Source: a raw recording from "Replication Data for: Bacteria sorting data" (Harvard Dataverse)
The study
Group A Streptococcus bacteria are carried by flow through a deterministic lateral displacement (DLD) device, a microfluidic pillar array that sorts particles by effective size (device 1 of the paper). The deposit holds the videos and images taken of bacteria inside the device and in batch; some show passages along pillar rows, others two outlets and an outlet reservoir.

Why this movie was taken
It is one of several short clips recording passages through the array, cropped by the authors to about two pillar rows; the label 'first Dc' is inferred to mean the section with the first critical diameter. Flow runs left to right. The large fixed circles are pillars; small moving objects are inferred to be bacteria or clusters. The species is non-motile, so movement is passive; whether the bacteria were alive, the strain and the flow rate are not recorded. Top: transmitted light, probably brightfield, 40X by file name. Bottom: the same frames smoothed, with static background and pillar vibration subtracted; mid-grey is no change, dark and bright are optical contrast, and faint pillar outlines are artefacts. No fluorescent marker or stimulus is recorded. All 178 frames; frame interval, duration and scale are unknown. JPEG-compressed source.

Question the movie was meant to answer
What path does an object carried by the flow take relative to the pillar rows, and does its orientation or shape change on the way?

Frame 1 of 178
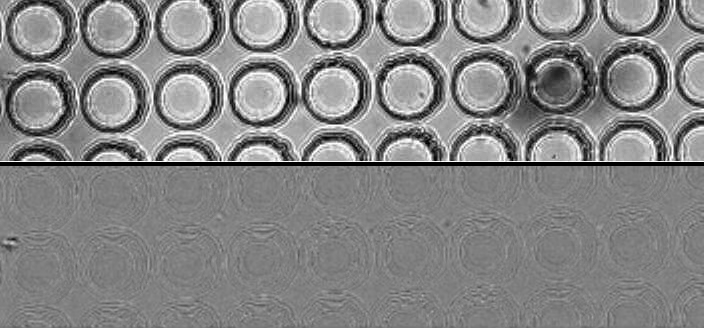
Group A Streptococcus is a non-motile coccus that divides in successive parallel planes and often leaves daughters attached, so a population can contain single cells, pairs, chains and clumps. In this DLD array, flow carries these units among pillars whose rows are slightly tilted to the stream. In DLD generally, a unit smaller than the critical diameter follows its streamline and periodically slips between pillars into the next row (zigzag). A larger one is held off each pillar by its own width, cannot stay in the thin layer of fluid that crosses rows, and is bumped along the tilt. For a chain, the effective size depends on orientation: lying along the pillar wall it presents roughly one cell width, whereas tumbling can make it act larger. The movie therefore asks which path a unit takes, and whether it rotates, bends or changes shape.

At the start, one compact object is just entering at the upstream end, in the lane just above the first complete pillar of the middle row. Its mixed dark and bright contrast, uneven along its length, suggests more than one cell, probably a short chain or small cluster, but individual cocci are not resolved. The lanes downstream hold no comparably clear object. A single frame cannot yet distinguish bumping from zigzag.

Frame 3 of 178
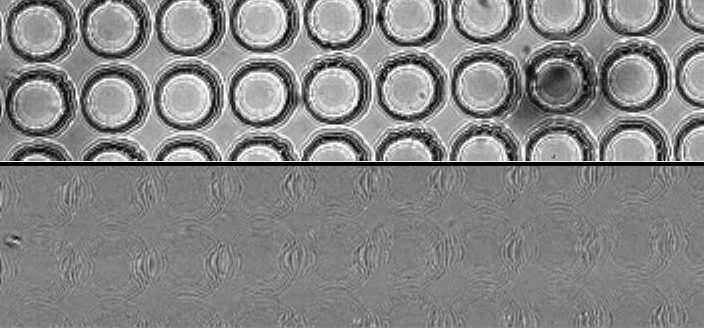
The bacterial unit is being carried onto the upstream shoulder of the first complete middle-row pillar. It has moved forward by only a few percent of the pillar spacing, with a slight drift toward the row above. That direction fits passive transport, because fluid reaching a pillar must divide and curve around it, and a non-motile coccus goes with it. The deflection alone does not show bumping: a unit small enough to zigzag would also be steered around the shoulder here. What matters is how close it passes to the wall and which side of the next pillar it takes.

The unit stays compact and moves as one piece, so any cells in it remain attached. Its dark and bright parts have shifted relative to each other, which could mean a small rotation, but a change in focal height would look similar. The new fringes beside the pillars repeat at every post, so they are vibration residue rather than passing bacteria.

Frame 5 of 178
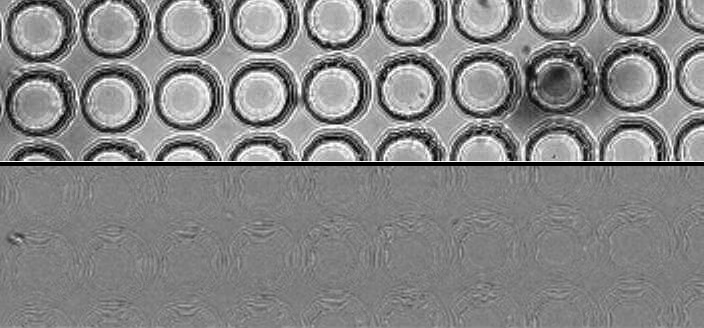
The bacterial unit is still being carried up over the upstream shoulder of the first complete middle-row pillar. It advances another few percent of the pillar spacing and drifts slightly toward the row above. It is entering the gap between the two pillars and keeps to the side nearer the lower one. There, drag from the wall probably slows the fluid and shears anything riding in it.

The unit remains one compact piece and has begun to turn. Its long axis lay within about 10-20° of the flow at first and now slopes about 30°, with the leading end tipping toward the pillar. Shear would turn a short chain this way, because the fluid farther from the wall moves faster and pushes the outer end ahead. Pillar fringes overlap so small an object and two frames are few, so the turn is still only probable.

Farther downstream, a few much fainter specks in the same lane also creep forward. They may be single cocci or out-of-focus cells, or just debris. Bumping and zigzag remain undecided until the unit clears this pillar.

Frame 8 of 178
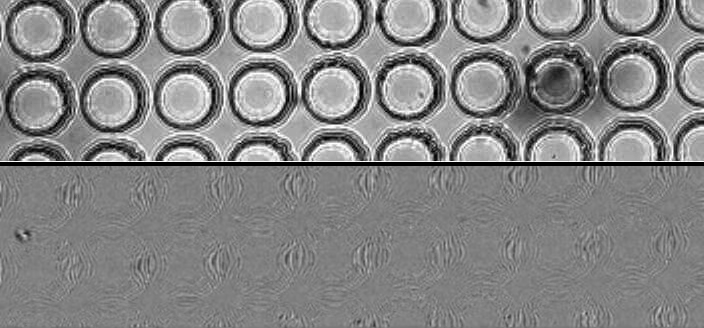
The bacterial unit is following the curved flow around the upstream shoulder of the first complete middle-row pillar, still short of its crest. It advances roughly a tenth of the pillar spacing while its sideways drift toward the row above becomes smaller. This flattening is expected for passive transport, because streamlines turn parallel to the row as they enter the narrowest part of the gap. The unit follows the pillar at a nearly constant distance from its centre, although the optical edge prevents a true wall clearance from being read.

The unit keeps rotating. Its bright core, flanked by dark edges, now slopes about 50° to the flow, compared with about 30° three frames earlier, with the leading end tipping further toward the pillar. A steady turn in one sense is what near-wall shear would do to a short chain, and it is hard to explain by a change in focal height. No bending is evident and no fragment separates, so any joined cells appear to stay together. Bumping and zigzag remain undecided.

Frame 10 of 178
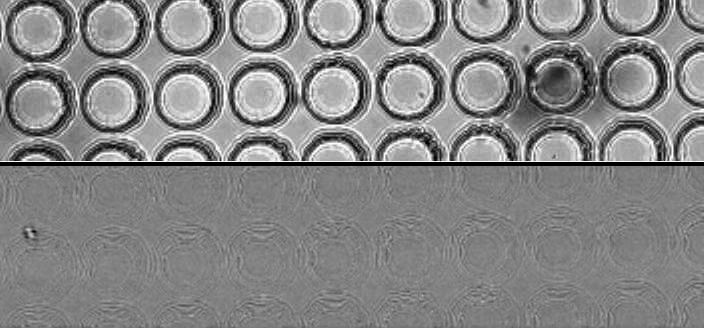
The bacterial unit is nearing the crest of the first complete middle-row pillar, carried by fluid squeezing into the narrowest part of the gap. It advances nearly another tenth of the pillar spacing in two frames, while its drift toward the row above becomes very small. Its per-frame advance is about twice what it was at frame 5, as expected where the same flow passes through a narrower opening. Its centre is now about as far from the upper pillar as from the lower one, so it runs near the middle of this narrow gap and not visibly against one wall.

The unit has turned further and now stands about 60-65° to the flow, its leading end toward the lower pillar. The turn has been steady since it entered, whereas pillar vibration repeats and reverses, so real rotation of an elongated unit is now likely. It is therefore entering the constriction nearly broadside, not aligned with the stream. No piece detaches. The downstream side of this pillar will be more telling for bumping versus zigzag.

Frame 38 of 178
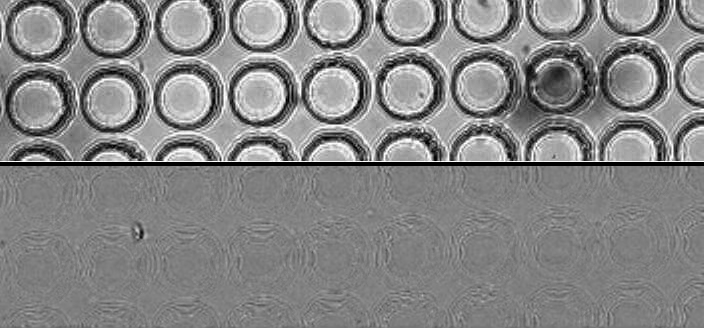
The flow has carried the bacterial unit past the first complete middle-row pillar and over the crest of the second, on the same side of both, so it has not crossed the row. That fits bumping but doesn't prove it: with rows this gently tilted, a zigzagging unit would cross only once in many pillars. At both crests its centre runs close to the middle of the narrow gap, at nearly the same height above the pillar, and its net sideways change is small.

It advanced faster into and through the narrow gap and slowed beyond it, from about 5 to 3-4% of a pillar spacing per frame at the first pillar and from about 7 to 4% at the second, strengthening the frame 10 suggestion of a speed-up in the constriction.

The unit passes the first crest nearly broadside and stays 70-80° to the stream across the whole open space beyond, where its elongated form shows in the unprocessed view too. Its shape blurs at the second crest, then it again stands almost straight across the flow on the downstream shoulder. Wall shear probably turned it on entry, and fluid spreading after each gap would tend to hold a short chain broadside. No piece separates, so any joined cells appear to stay together.

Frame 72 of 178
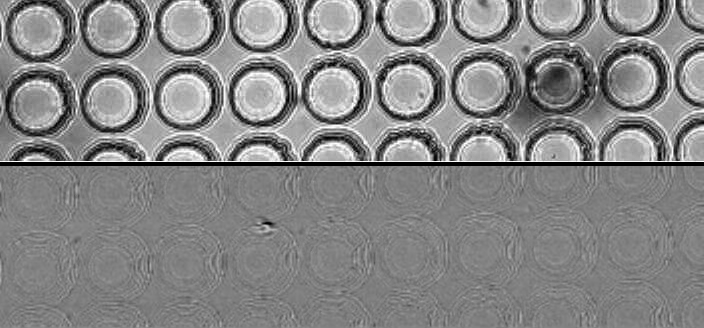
The bacterial unit has stayed in the same lane, passing the third middle-row pillar on the same side as the first two and now clearing the crest of the fourth. It is drifting toward the upper row along with the tilt. Its centre passes each of the four crests near mid-gap, at the same height above the pillar to within about 2% of the pillar spacing. A zigzagging unit should sink a little closer to each successive pillar, so this strengthens the case for bumping, although four pillars remain too few to exclude a later crossing. The unit roughly doubles its speed between the open space and the constriction, repeating the earlier pattern.

The unit stood across the flow after pillar two and about 70° to it, with weaker contrast, after pillar three. Approaching pillar four it swings round over about ten frames to lie within about 15° of the flow at the crest. Its leading end lifts away from the pillar, opposite to the first turn. Wall shear alone would not reverse the turn, whereas converging flow stretches fluid lengthwise and can pull a short chain into line. Crest fringes run the same way and may exaggerate the final alignment. Bending is unproven, and no fragment visibly separates.

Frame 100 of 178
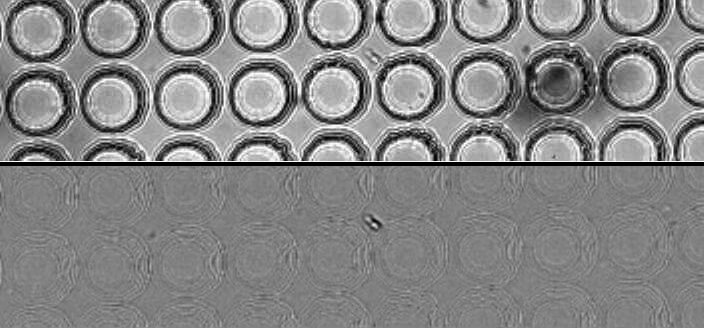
The flow has carried the bacterial unit over the fifth middle-row pillar, still on the same side, into the open space before the sixth. It has again moved slightly toward the upper row with the tilt and cleared the fifth crest at the same height as earlier ones, strengthening the case for bumping, though a later zigzag crossing remains possible. It slows to about half its crest speed as the gap widens. On the way it overtakes a much fainter speck in the same lane, which reappears behind it, so the two neither stick nor merge.

The clearer event is a rocking rotation, seen twice. After pillar four the leading end tips toward the pillar until the body sits at about 40° to the stream, then the unit swings back almost into line at the fifth crest and tips to about 40° again beyond it. Its path stays almost level, so it is not simply pointing where it travels. Near-wall shear would tip it this way, spreading flow could help, and converging flow before the next gap would realign it. The tilt persists away from the crest fringes and shows in the unprocessed view, making real reorientation more convincing than at frame 72. Its elongated, apparently two-part contrast suggests a pair or short chain, with no visible bending or separation.

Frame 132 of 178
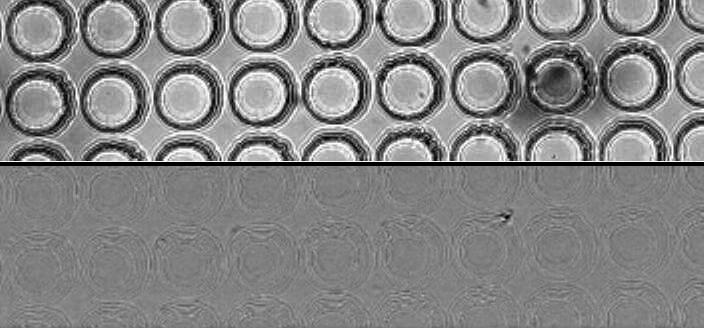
The flow has carried the bacterial unit past the sixth and seventh middle-row pillars, still on the side facing the upper row, and it has drifted a little further toward that row with the tilt. Seven pillars without a crossing strengthen the case for bumping, though a rarer zigzag step is still possible. The unit roughly doubles its speed from the approach to the crest of the seventh pillar.

Approaching that pillar, the unit leans about 45° with its leading end away from the wall, the opposite lean from frame 100. It then flattens steadily until it lies along the flow near the crest, turning in the same sense as the earlier tipping. Faster fluid farther from the wall would turn a short chain that way, so it is probably tumbling, with converging flow helping the alignment. The full turns cannot be counted. On the downstream shoulder its contrast becomes irregular, so bending is not shown, and no piece separates.

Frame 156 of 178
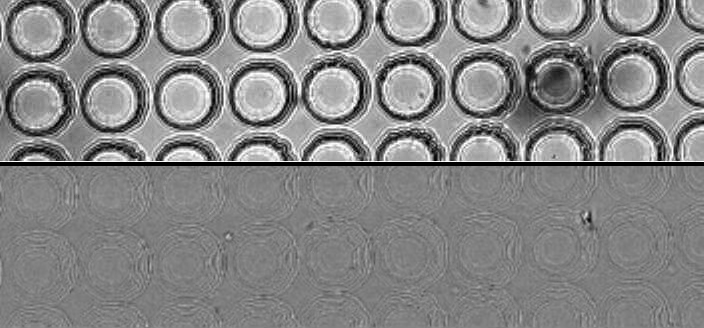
The flow has carried the bacterial unit over the crest of the eighth middle-row pillar and onto its downstream shoulder, still on the side facing the upper row. Eight pillars without a crossing keep bumping the favoured reading. In the open spaces before and after this pillar, however, the unit dips deeper toward the recess between pillars, to nearly twice its earlier distance below mid-lane. Pillar eight looks dark and rough, and a fixed spot sits at its upstream shoulder, so material stuck there may disturb the flow or the outline. The unit slows to about half its crest speed as the gap widens.

Before pillar eight the unit leans about 40°, leading end away from the pillar, then flattens to lie roughly along the flow near the crest. Beyond it, the leading end tips toward the pillar until the body stands across the stream. This repeats the turn after pillar five and matches the broadside posture after pillar two, so near-wall shear and spreading flow probably reorient it repeatedly. Its irregular crest contrast hides any bending, and no fragment separates.

Far upstream, a much smaller speck creeps over the crest of the third pillar, very close to its outline and on the upper side, then sinks slightly into the recess before the fourth. If it is a single coccus, it was a zigzag candidate, but it has not crossed the row here.

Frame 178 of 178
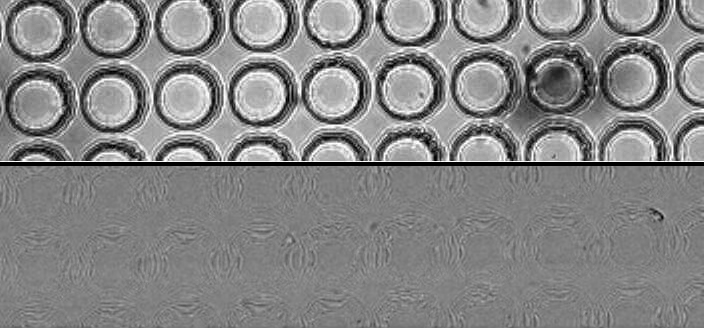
The flow has carried the bacterial unit over the ninth middle-row pillar to its downstream shoulder, still on the side facing the upper row. After the deeper dip it rises again to clear the ninth crest at the same height as the early ones. Nine passages without a crossing make bumping the best reading for this stretch, though a zigzag step beyond it remains possible. The unit creeps through the open space after pillar eight, then moves rather more than twice as fast over the crest, as before.

The unit keeps turning in the sense it began after pillar eight. From standing across the stream, its upper end swings forward and down until the body lies along the flow at crest nine. This completes about half a turn since crest eight, in roughly 23 frames, so here it tumbles and does not just rock back. Beyond the crest its leading end again tips toward the pillar, to about 40°. Wall shear explains the sense of the tumble, with converging flow helping the final alignment. On the upstream shoulder it forms a thin arc following the wall, the best hint yet of a chain bending, but refraction at the pillar edge could mimic it. No fragment visibly separates.

The small speck I flagged as a zigzag candidate passes over pillar four on the upper side, faint near the crest, and reappears on its downstream shoulder, so it shows no crossing.

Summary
Group A Streptococcus cannot swim, so fluid carries each cell, pair or chain through the pillar array, and effective size and orientation determine its route. In DLD generally, small units periodically slip between pillars into the next row, while larger ones are bumped along the tilt (PMC8951003).

One compact unit, probably a pair or short chain, enters above the first complete middle-row pillar at frame 1. It has passed two pillars by frame 38, seven by frame 132, and is on the ninth's downstream shoulder at frame 178, at roughly 20 frames per pillar. It always stays on the side facing the upper row and climbs with the tilt. Its centre passes the crests near the middle of the narrow visible gap and sinks a little toward the row between them. It roughly doubles its speed in the gaps and slows beyond them, as expected for passive transport.

Its axis turns repeatedly. It rotates from along the flow to broadside while entering the first gap (frames 1-12) and stays nearly broadside in the next two open spaces. It then rocks between alignment at crests four and five (frames 71, 90) and about 40° beyond them (frames 79, 100), and makes about half a turn between crests eight and nine (frames 150-172). No fragment visibly separates. Much smaller specks move slower in the same lanes; one is overtaken without sticking, and those that can be followed also stay in their row. Real time and speed are unknown.

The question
The movie answers this partly. The path is clear for one unit: it follows the middle row over nine pillars without crossing (frames 1, 38, 132 and 178). Bumping is the best reading, and the authors label the clip 'displaced'. The strongest evidence is that its height above each crest does not shrink: it stays within about 2% of a pillar spacing, except at the dirty eighth pillar, where it is slightly lower and contrast is poor. A zigzagging unit should move closer pillar by pillar. The rows climb about 4% of a spacing per pillar, so if the stream runs along the frame a zigzag step would come only about every 24 pillars, and one outside this stretch cannot be excluded.

Orientation changes. The steady turns at the first pillar, after pillars four and five, and between pillars eight and nine are the best evidence. Turns around pillars three, six and seven are partly unreadable, so full rotations cannot be counted throughout. Shape change is unresolved: the arc on pillar nine's upstream shoulder (about frames 167-170) suggests bending, but pillar-edge refraction could mimic it.

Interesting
1. The unit sometimes rocks back into line before a crest and sometimes tumbles on. Wall shear turns it one way, and converging flow can pull it back, so a chain's effective size could vary along its route. I am moderately confident that turning is linked to pillar passage; pillar vibration recurs about every nine frames, near half the passage time, but the turns run steadily through longer stretches. Tracking many chains of known length at several flow rates, with vibration removed, would test this.

2. The thin arc along pillar nine could be a flexible chain bending at its cell junctions. My confidence is low. Fluorescent wall labelling and faster, higher-magnification imaging should show whether the angles between cells change; rigid rods of the same size would be a control.

3. The unit apparently holds together through nine sheared gaps, which could reflect incompletely separated septa or surface adhesion. I am fairly sure no large piece leaves, but a single lost coccus could be missed. Counting cells per chain before and after the device, across flow rates and with a cell-wall hydrolase as a comparison, would test linkage strength.

